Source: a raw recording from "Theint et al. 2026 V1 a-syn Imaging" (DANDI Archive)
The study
Lewy body dementias involve alpha-synuclein aggregates in cortical neurons and impaired visual perception. Thy1-jRGECO1a mice were injected in primary visual cortex (V1) with alpha-synuclein pre-formed fibrils, which seed aggregates, or a control solution, then imaged awake through a cranial window over the following months. The collection was made to ask how this pathology affects spontaneous and visually evoked neuronal activity.

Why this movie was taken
It is one of many recordings, not chosen for what it shows, and may be uneventful. Awake head-fixed mouse 432, 4 months after injection (fibrils or control not stated), upper layers of V1, 106 µm deep, in front of a black screen; no stimulus. Two-photon imaging of the red calcium indicator jRGECO1a, which brightens when neurons and their processes fire; it does not report aggregates. Left: fluorescence, fixed contrast. Right: same field, dF/F over each pixel's 30th percentile in this clip, black 0% to white +60%; faint flickering grain is photon noise. Pixels 1.1 µm. The clip is 0 to 59.6 s, 150 frames about 0.4 s apart, each averaging 4 raw frames (10 Hz), so fast events are blurred. Frames were rigidly aligned and smoothed; motion in depth and bleaching are uncorrected.

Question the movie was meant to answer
Without visual stimulation, does fluorescence change in this field, and if so where, when and how strongly?

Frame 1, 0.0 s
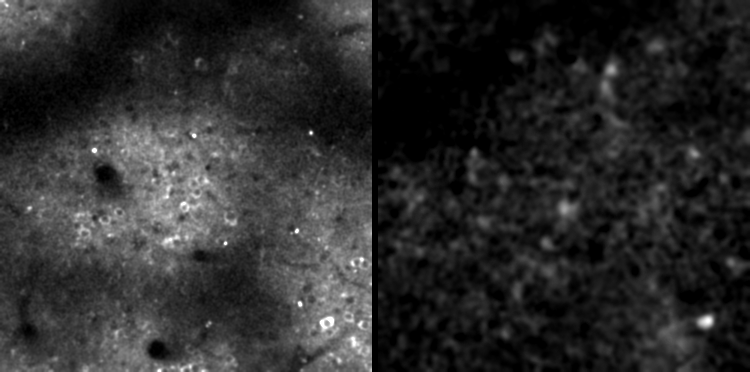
This is layer 2/3, or its border with layer 1, in V1 of an awake mouse. Excitatory neurons, mostly pyramidal cells in Thy1 lines, express jRGECO1a. Spikes open voltage-gated calcium channels, and the calcium that enters binds the indicator and brightens it. In layer 2/3 of V1 in Thy1-jRGECO1a mice the signal halves in only about 110-180 ms after the last response peak (PMC6181368), so a signal that outlasts one frame usually means several spikes or a large calcium load. The cell bodies appear as rings because the indicator stays largely out of the nucleus, and the haze between them is neuropil, the mesh of dendrites and axons. Blood vessels carry no indicator, leaving round dark holes where they dive through the plane, while the broad dark bands are probably shadows of surface vessels. The compact, very bright dots are probably indicator accumulated in lysosomes, as known for jRGECO1a (PMC4846379), rather than active cells.

With only a black screen, firing should come from recurrent, thalamic and arousal-related input. The clip tests how much of it occurs here; it cannot show aggregates or tell fibrils from control.

At the start activity is sparse. One soma near the lower right edge, also bright in raw fluorescence, is well above its own baseline, probably after recent spiking, and a central soma is moderately raised. A faint elongated signal higher up could be a process. The neuropil is mildly raised, by about 5%, over most of the field except the upper left.

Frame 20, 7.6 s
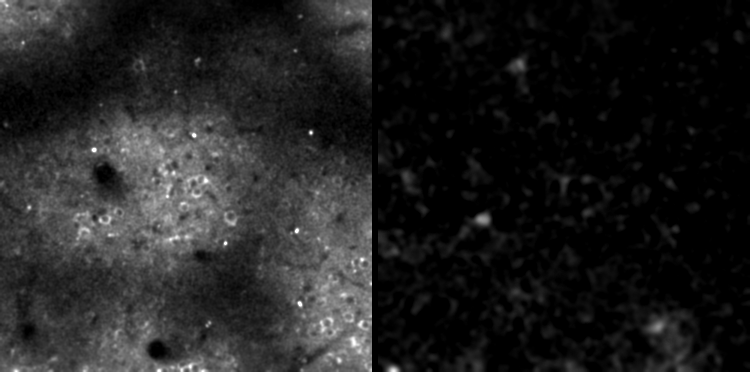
Individual V1 neurons are taking brief turns being active, with no population burst. The lower-right soma loses about half its signal by 0.4 s and is near baseline by 1.2 s, as calcium clears after a short spike burst. At 2.4 s two cells near the left edge brighten strongly. The upper one is a brief flash, while the lower one dips, reaches at least +60% again at 3.6 s and fades by 4.4 s, so it fired at least two separate bursts.

At 4.4 to 4.8 s a soma in the vessel shadow high in the field brightens by well over +60%, its ring standing out in raw fluorescence, and at 4.8 s a thin process beside it brightens too, probably a dendrite. At 6.8 s the same left-edge cell fires again together with a neighbour about 50 µm away, both at the top of the scale, and the lower field's neuropil is raised with them. At 7.6 s a ring-shaped soma in the cluster below the large vessel is moderately active. This sparse, staggered firing is typical of layer 2/3, probably because strong inhibition lets few pyramidal cells reach threshold.

The neuropil flickers by a few percent from frame to frame, which could be shared synaptic input. A diffuse patch at lower right recurs, perhaps from local dendrites and axons.

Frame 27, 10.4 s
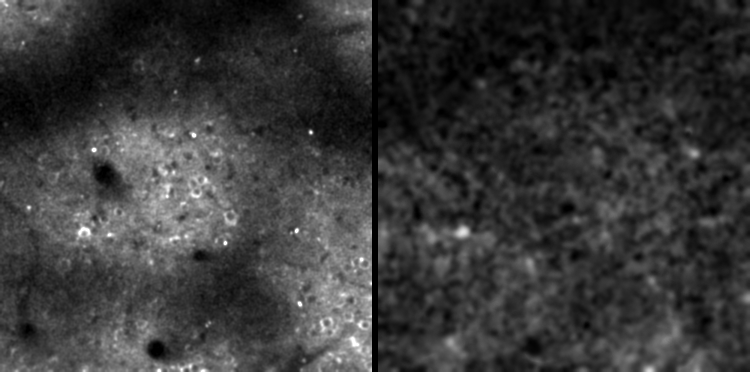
V1 neurons keep taking turns, and the interval ends with a change shared across the field. The ring-shaped soma active at 7.6 s fades within 0.4 s. At 8.4 s a cell near the left edge is strongly active and the large soma at the edge of the central cluster is moderately raised. At 8.8 s a soma in the shadow toward the lower right becomes distinct, is weaker at 9.2 s and dim by 9.6 s, consistent with a short spike burst. The large central soma is weakly raised again at 9.6 s and weaker at 10.0 s, probably from a few more spikes.

At 10.4 s the neuropil brightens broadly within one frame, from near its lowest level to about +10% and more in the lower field, while a neighbour of the 7.6 s cell is strongly active. Shared input, perhaps from an arousal change, could depolarize many dendrites and axons together; in other V1 recordings neuropil activity is coherent over at least 200 µm (PMC5519560). Few somata join at this moment. The small dark spots in the haze fit structures that do not follow neuropil calcium, such as the compact dots, which keep their own brightness. The upper rings have been changing gradually for about two seconds, so the tissue is moving slowly in depth, but that drift does not match a rise completed in one frame.

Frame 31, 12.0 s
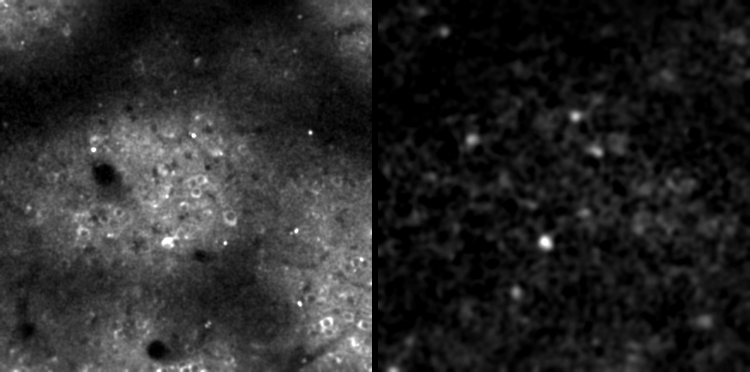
More V1 neurons become active close together than at any earlier point, though each still has its own time course. The neuropil signal sags at 10.8 s, returns slightly stronger at 11.2 s, about 12% above baseline, then declines to a few percent by 12.0 s. During the second rise, a soma below the large vessel, about one cell width from the one active at 10.4 s, brightens, as do a ring-shaped soma just right of the central cluster and several lower cells. At 11.6 s a soma on the cluster's lower margin jumps to at least +60% within one frame and stays bright at 12.0 s, probably a spike burst; two upper cells join it and remain raised, though weaker, at 12.0 s.

Shared depolarizing input best fits this sequence: the neuropil rises first, and different cells then pass threshold at slightly different times, with the number of raised somata peaking at 11.6 s as the haze starts to fall. The right-hand ring, at the top of the scale at 11.2 and 11.6 s, is nearly gone at 12.0 s, a fall that jRGECO1a can make in 0.4 s once spiking stops. The compact dots stay at their usual brightness through the rise and fall, which argues against a change of focal plane. The lower-margin soma remains the strongest single response.

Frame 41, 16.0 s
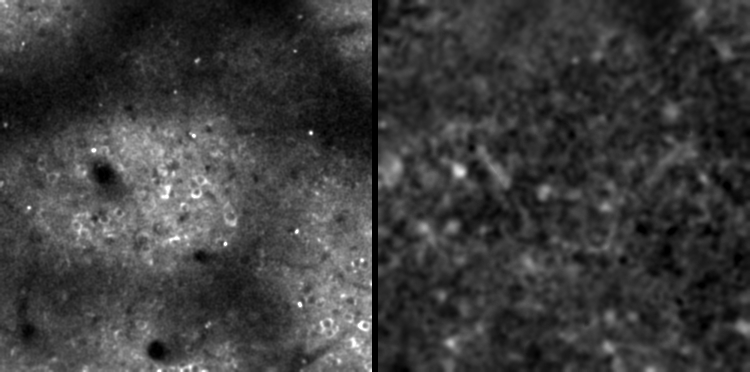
Single V1 neurons keep firing in brief turns, then the network goes nearly silent before another field-wide rise. The lower-margin soma is down to about +10% by 12.8 s, so its burst was short. At 12.4 s a cell above the large vessel, already raised at 11.6 s, reaches the top of the scale again, and a soma near the left edge does the same; both are much weaker 0.4 s later. At 13.2 s a ring-shaped central soma and a cell to the upper right brighten strongly; both have faded by 14.0 s. An upper-cluster cell is active at 12.0 s and again from 14.0 to 14.8 s, so it fired in repeated bouts. At 15.2 s almost all somata and neuropil sit at their floor.

The neuropil climbs at 15.6 s and by 16.0 s the whole field is raised by about 12%, with a spot left of the vessel and a central soma standing above it. Arousal-related or other shared input could do this: more somata exceed their local haze than in the silent frame, and the compact dots and upper rings change little across the step. The straight strip beside the large vessel could be a dendrite or the edge of the vessel's shadow displaced sideways, so movement contributes at least locally in doubt.

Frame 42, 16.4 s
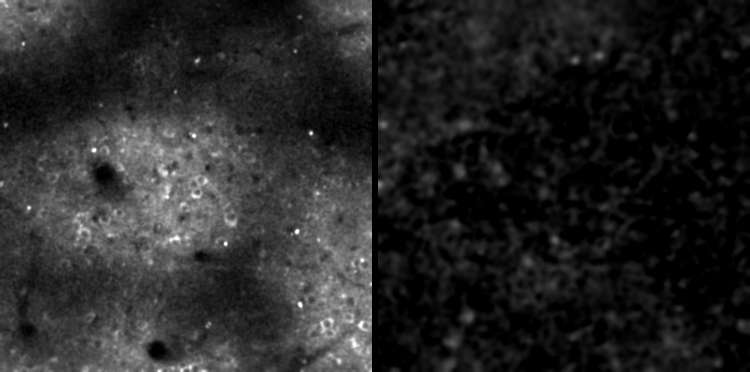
The field-wide rise collapses within 0.4 s, leaving V1 much quieter. Neuropil over most of the field falls from about +12% to +3%, and the central soma fades with it. Dendrites and axons could stop receiving shared input this abruptly: with a half-decay of 110-180 ms in layer 2/3 of V1 in Thy1-jRGECO1a mice (PMC6181368), most of the signal can clear in one 0.4 s frame. The upper rings and the compact dots look much the same before and after, so a jump in depth is not needed to explain the fall. The strip beside the large vessel breaks up into a faint patch, as either a clearing dendrite or a shifted shadow edge would.

The cell left of the vessel is the best candidate for somatic firing, because it drops from about +50% to +20% in the same place, as decaying calcium would. A few other spots, including one toward the lower left, remain faintly above baseline, too weak to call spiking. Residual haze persists mainly at the upper left, so the fall was not perfectly uniform.

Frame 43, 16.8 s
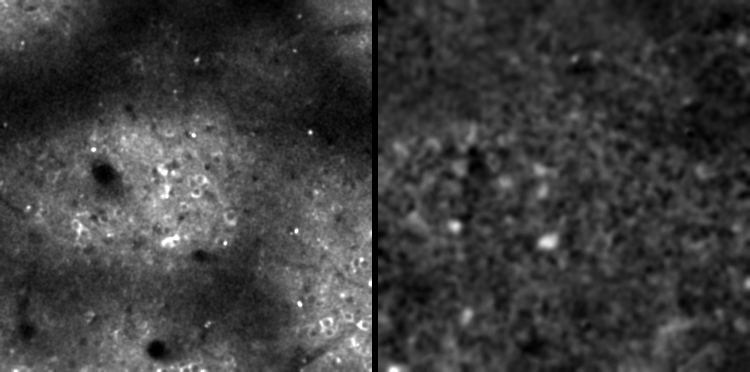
Two V1 neurons stand out from another field-wide rise as the best candidates for fresh spiking. A soma on the central cluster's lower margin, apparently the one active at 11.6 s, jumps from near baseline to nearly the top of the scale within 0.4 s, and its body is visibly brighter in raw fluorescence. A smaller soma in the cluster below the large vessel brightens similarly. Calcium entry during a spike burst can raise jRGECO1a this fast, and both far exceed the haze. Two central cells rise moderately, and spots at the lower-left and right edges brighten, though edge signals are less secure.

The neuropil rises again to about +12%, as high as at 16.0 s, so two waves of signal are separated by a single quiet frame. Shared input to dendrites and axons, with a few somata driven past threshold, would explain both parts. A dark patch along the vessel comes with a sideways step of less than one pixel in the alignment of this frame, so it need not mean a change in depth, and the compact dots keep their brightness. The cell left of the vessel remains only moderately raised, now barely above its surroundings, which weakens its case as decaying calcium.

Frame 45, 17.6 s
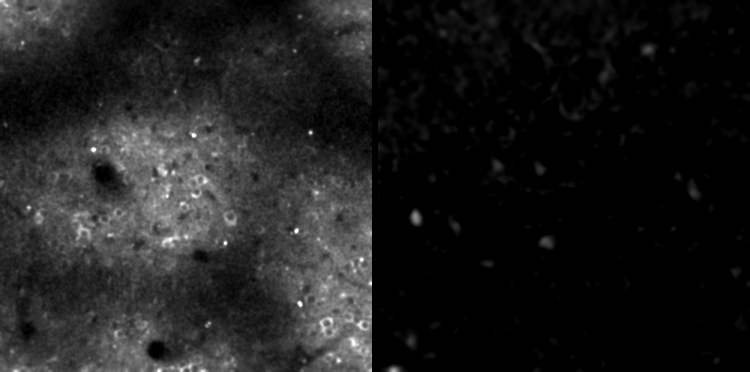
A third V1 neuron joins the two that brightened at 16.8 s, then all three decline as the field-wide signal collapses. At 17.2 s a soma toward the left edge, where there had been only a diffuse faint patch, becomes a compact, strongly raised spot, probably from a fresh spike burst. The lower-margin soma rises further to the top of the scale, so its response is not a one-frame flash. The smaller soma below the large vessel stays about as far above its falling surroundings as before, and central cells remain moderately raised.

Thus the somata hold or gain signal while the neuropil has already halved, as expected if shared input reaches the processes first and a few cells go on spiking. By 17.6 s the neuropil reaches its floor, while the left soma stays clearly raised and the lower-margin soma weakly so. These residues fit calcium clearing after spikes, and the wider drop is no faster than this indicator can follow. Thin curved signals in the upper field could be dendrites or shifted edges; they are too faint to call activity.

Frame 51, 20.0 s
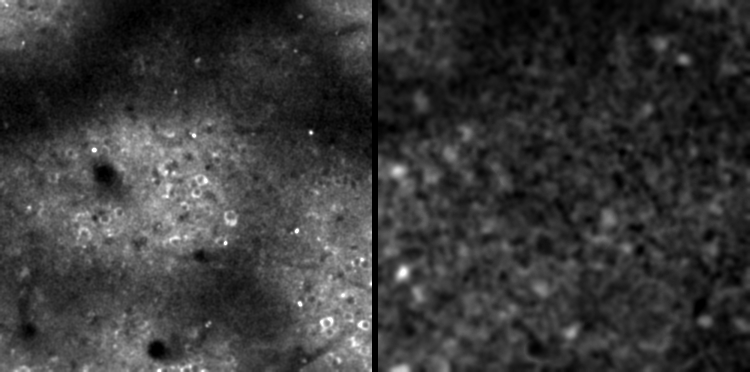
V1 returns to sparse, one-at-a-time activity, ending in another field-wide rise. The left soma from 17.2 s is gone by 18.0 s, while the lower-margin soma fades through a weak signal lasting until 18.4 s, perhaps kept up by a few late spikes as calcium is cleared. At 18.4 s a cell to the upper right, the one active at 13.2 s, is strongly raised and gone 0.4 s later. At 18.8 s a ring-shaped soma in the central cluster brightens clearly, in raw fluorescence too, and is back near baseline by 19.2 s, probably after a few spikes. Single cells near the left and lower edges then take brief turns.

The upper soma in the vessel shadow is raised at 18.8 and 19.6 s and weaker between. At 19.6 s a halo also surrounds the large vessel, so slight tissue movement or a change in vessel width could explain part of these signals.

By 20.0 s the neuropil rises within one frame to about +10% across most of the field. Shared input is the likelier cause, because several somata brighten with it and the compact dots do not. A soma near the left edge rises far above this haze, to nearly the top of the scale, making it the best candidate for fresh spiking.

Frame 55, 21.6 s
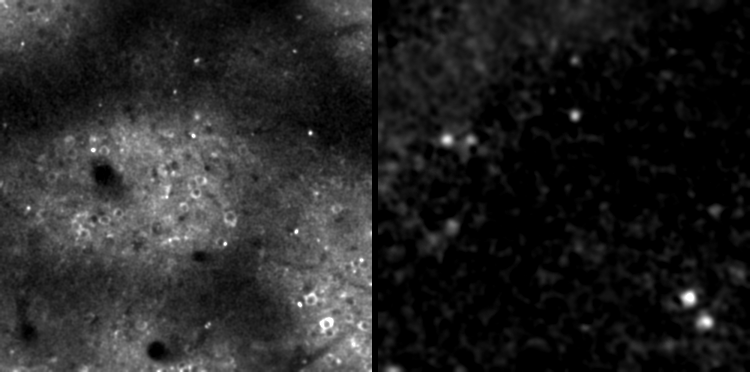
Two V1 neurons near the lower right edge, about 30 µm apart, become active together, the clearest overlapping activity of similar strength so far in nearby cells. Both are raised at 20.8 s, led by the soma that was active at the start. Its upper neighbour then jumps to the top of the scale at 21.2 s, and both stay strong at 21.6 s. Their rings also brighten in raw fluorescence while the neuropil falls to near its floor, so spiking explains this better than a field-wide rise. They probably share input or connect, but 0.4 s sampling cannot show which.

A soma above the central cluster stays raised from 20.4 s, peaking at 21.2 s, probably from repeated spikes. A central cell brightens at 21.2 s. Above the large vessel one cell is moderately raised by 21.2 s and its neighbour becomes strong at 21.6 s.

The left-edge soma of 20.0 s drops to about a third of its signal in one frame and is raised again at 20.8 s, a time course that fits short bursts with fast calcium clearance. Haze lingering at the upper left comes as the rings there change, so it probably reflects slow tissue movement.

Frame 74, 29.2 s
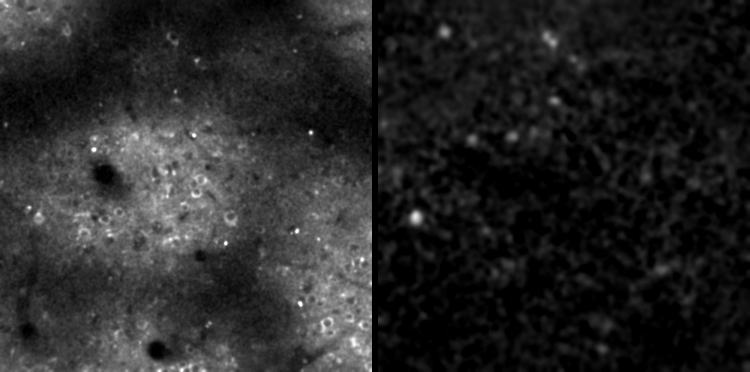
The lower-right pair goes on firing a little longer, then sparse, one-at-a-time activity returns. Both cells are still well raised at 22.0 and 22.4 s, the lower near the top of the scale again at 22.4 s, while a cell above and left of the large vessel is strongly active over the same frames. By 22.8 s the upper cell of the pair is near baseline and the lower only weakly raised. Both are modestly raised around 24.0 s, perhaps from new spikes driven by common input, then drop out again.

Activity then appears in other cells. One spot above the large vessel is raised at 24.0 s. At 25.6 s the soma higher up in the vessel shadow nears the top of the scale while its ring stands out in raw fluorescence, so a spike burst is likely; by 26.8 s almost every soma is quiet. A soma near the left edge is raised around 26.0 to 26.4 s, absent by 26.8 s, then jumps to at least +60% at 28.4 s and is still strong at 29.2 s, longer than one short burst should last, so it probably kept spiking. Two upper somata are moderately raised too.

The haze at the upper left around 22 s accompanies changing rings there, so slow movement in depth probably explains it; the weaker haze in the lower field at 26.8 s could be regional input.

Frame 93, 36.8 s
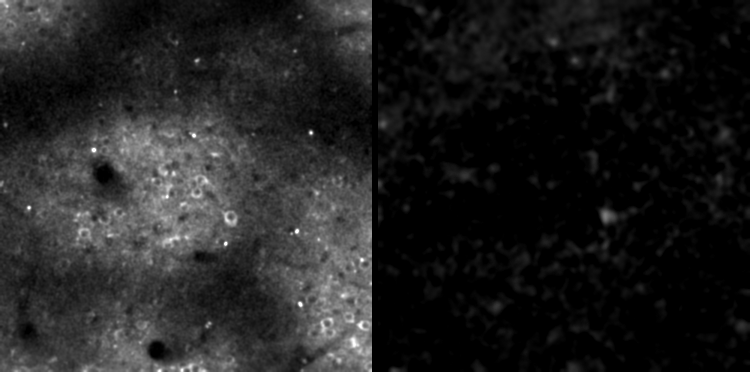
V1 drops toward near silence, with few somata active at a time, until one cell starts a strong response near the end. The left-edge soma, strong at 29.2 s, is almost at baseline by 29.6 s, so its calcium clears within about half a second. At 30.8 s the lower-margin soma of the central cluster and the upper cell of the lower-right pair brighten strongly for one frame or so, probably from short bursts. Weak rises in left-edge cells at 31.2 to 31.6 s could be a few new spikes.

The ring-shaped central soma then brightens at 34.0 s and again at 35.2 s, each time fading within 0.4 s. The large ring-shaped soma right of the cluster is weakly raised at 35.6 s, jumps to the top of the scale at 36.0 and 36.4 s, its whole ring bright in raw fluorescence, and is down to about half by 36.8 s. It does so whether the haze is moderate or at its floor, so a spike burst lasting about a second is the likely cause.

The neuropil stays within a few percent of baseline for most of the interval. Weaker recurrent or arousal-related drive could explain the lull.

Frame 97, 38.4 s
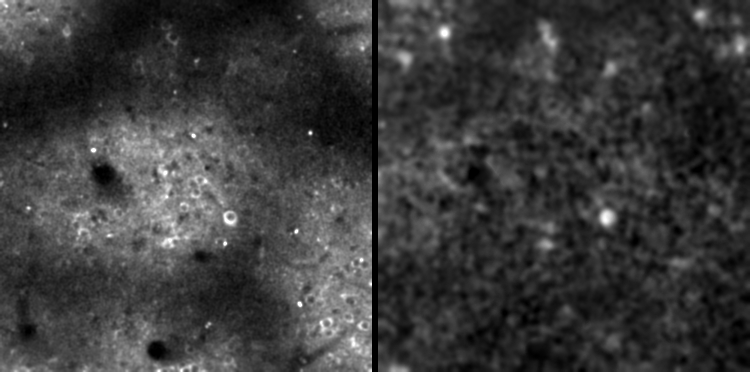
The large ring-shaped soma right of the central cluster keeps firing. After weakening at 36.8 s it recovers to near the top of the scale by 37.6 s and stays there, with hardly any dip, through 38.4 s. It stays raised whether the haze is low or high, so spiking is secure. Calcium would clear from a single burst well within this time, so the cell must fire repeatedly and top it up.

Other V1 neurons contribute briefly. A lower-right cell flashes at 37.2 s and is much weaker by 37.6 s, while the lower-margin soma is mildly raised throughout. A spot above and right of the large ring is active at 37.6 s, followed by a faint streak that could be a process.

At 38.4 s the neuropil rises to about +11% and more somata exceed their local haze than at almost any earlier moment, several of them in the upper field and two above +35%, including an upper-left cell that brightens in raw fluorescence. Shared input reaching dendrites and somata together fits this best. The compact dots keep their usual brightness and the upper rings do not change abruptly, so a depth shift is the weaker explanation.

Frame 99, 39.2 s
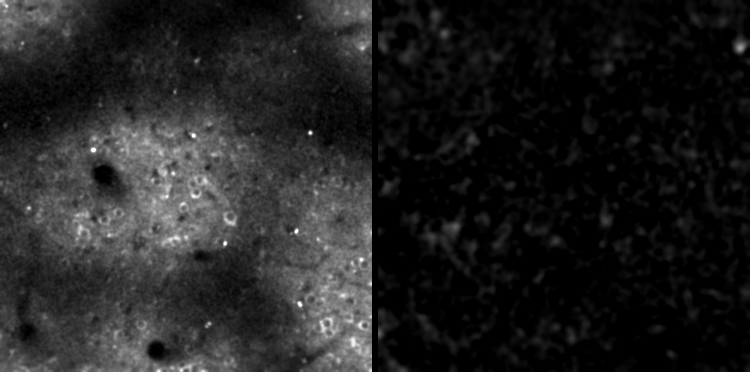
V1 goes from a field-wide rise with a few active cells to almost complete silence within 0.8 s. The large ring-shaped soma loses more than half its signal by 38.8 s, then tapers, as calcium does when a cell stops firing. Meanwhile a soma in the cluster below the large vessel and a small cell above the vessel brighten strongly, in raw fluorescence too, and a cell at the upper right edge strengthens as well. Short spike bursts explain these rises: one frame later the upper-right cell is a little over half as strong and the other two just over a third, ordinary steps for an indicator with a half-decay of 110-180 ms in Thy1 mice (PMC6181368).

By 39.2 s the neuropil is at its floor. Its fall, from about +11% to +8% and then under +2%, is no faster than that of the somata, so it is consistent with dendrites and axons losing a shared input together. The upper rings begin to change slowly over this second, so some movement in depth is present, but it is too gradual to account for the silence.

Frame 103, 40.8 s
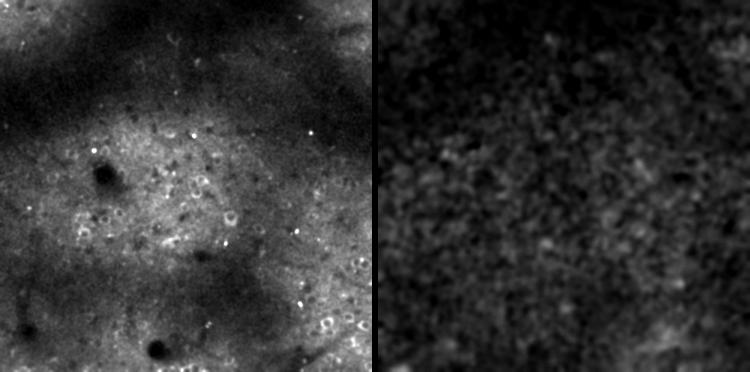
V1 neurons stay close to silent for another second, then the field-wide signal returns with little sign that many cells are firing. The upper-right edge cell is almost at baseline by 39.6 s, while the large ring-shaped soma and a smaller neighbour to its right are only weakly raised. The neighbour is weakly raised again at 40.4 s, which might reflect a few spikes. However, its ring and that of an upper soma emerge during this lull in raw fluorescence while upper-field structure drifts, so slow movement in depth could simply have brought them into better focus.

By 40.8 s the neuropil brightens within one frame from its floor to about +7%, most strongly toward the lower right and least at the top. The depth drift spreads over about two seconds and is strongest in the upper field, so it does not fit a one-frame rise centred elsewhere. Shared input to dendrites and axons that leaves most cells below threshold is the more likely cause. Only a few spots, including the cluster's lower-margin soma, exceed the haze. No soma provides secure evidence of a large spike burst here.

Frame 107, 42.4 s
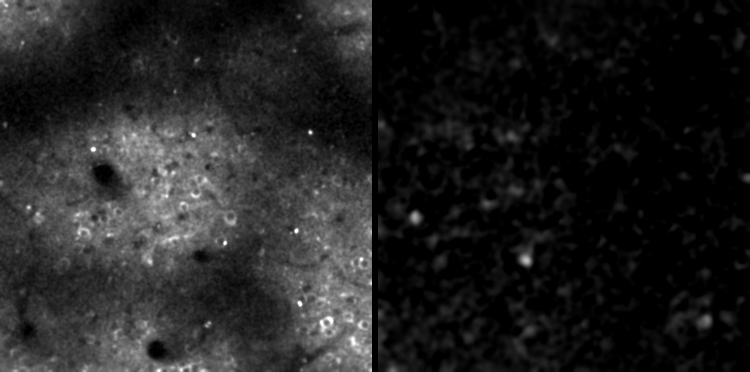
Two widely separated V1 neurons fire strongly on a renewed field-wide rise, giving secure evidence of spiking again. The neuropil, slightly lower at 41.2 s, reaches about +8% at 41.6 s, and in that frame a soma near the left edge jumps from baseline to the top of the scale and the lower-right soma rises strongly, both clearly brighter in raw fluorescence. At 42.0 s the left cell is still strong and the lower-right cell brighter still, although the neuropil has halved. By 42.4 s both have weakened but remain above baseline, as expected when calcium is cleared after a spike burst. The two cells lie about 340 µm apart and start with the neuropil, so shared input, perhaps arousal-related, is plausible, though chance cannot be excluded.

The soma on the central cluster's lower margin stays moderately raised through 41.6 s, then fades, probably after fewer spikes, and two cells above the vessel are briefly raised at 41.6 s. At 42.4 s another cell just below that margin brightens to about +35%, with a faint extension that could be a dendrite. The neuropil is then near its floor and the upper rings hold steady, so a short burst in this cell is likely.

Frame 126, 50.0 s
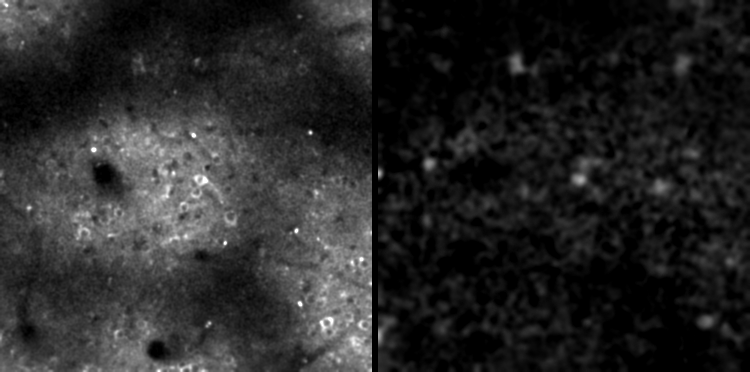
V1 goes back to sparse firing passed from cell to cell, with one broader episode. A soma just below the large vessel is active at 43.2 s and strong at 43.6 s, and a cell lower in the field follows at 44.0 s. At 44.8 s the neuropil rises with almost no cell standing out, so broad neuropil change and strong somatic firing are separable. As it climbs to about +7% at 45.2 to 45.6 s, several somata do fire, including cells above and below the large vessel and the upper cell of the lower-right pair. At 46.4 s a neuron near the upper right corner reaches the top of the scale and its ring stands out in raw fluorescence while most neuropil is low, secure evidence of a spike burst. Two cells, left of and above the vessel, follow moderately at 47.6 s; at 48.8 s a soma in the cluster below it fires strongly, also clearly in raw fluorescence.

At 49.6 s a soma in the central cluster brightens to about +40%, together with short stretches of process on both sides of it, and it stays raised at 50.0 s while the processes weaken. This is probably a spike burst whose calcium signal also spread into the cell's dendrites. The upper rings hold steady meanwhile.

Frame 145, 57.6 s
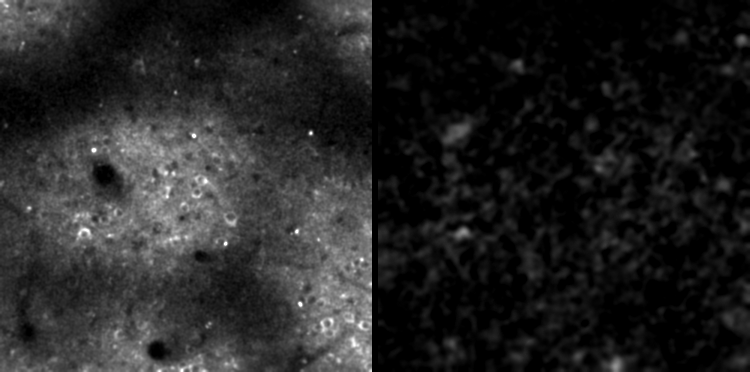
V1 alternates between short bouts in a few neurons and the quietest stretch of the clip so far. The upper cell of the lower-right pair is active from 50.8 to 51.6 s, strongest at 51.2 s while neuropil elsewhere is at its floor, so a spike burst is likely; its partner is only faintly raised, showing that the two can be active separately. A central cell also fires at 51.6 s.

At 52.0 s the neuropil rises to about +8%, and a left-edge soma brightens with it, reaching the top of the scale at 52.4 s in dF/F and standing out in raw fluorescence. Cells near the vessel and the large right-hand ring join moderately, so shared input is likely. From 52.8 to 56.0 s most somata are quiet and the neuropil stays near its floor, so the drive to this network seems to lapse.

At 56.4 s a soma above the central cluster peaks, also clearly in raw fluorescence, with a faint tail that may be a dendrite. It stays strong at 56.8 s as the neuropil rises by about 6% and several other cells brighten, then declines to a weak signal by 57.6 s; the neuropil falls back to its floor in one frame at 57.2 s. A cell below the vessel is weakly raised at 56.4 s and again at 57.2 to 57.6 s, perhaps through further spikes, but the rings are changing in this stretch, so slow movement in depth may contribute.

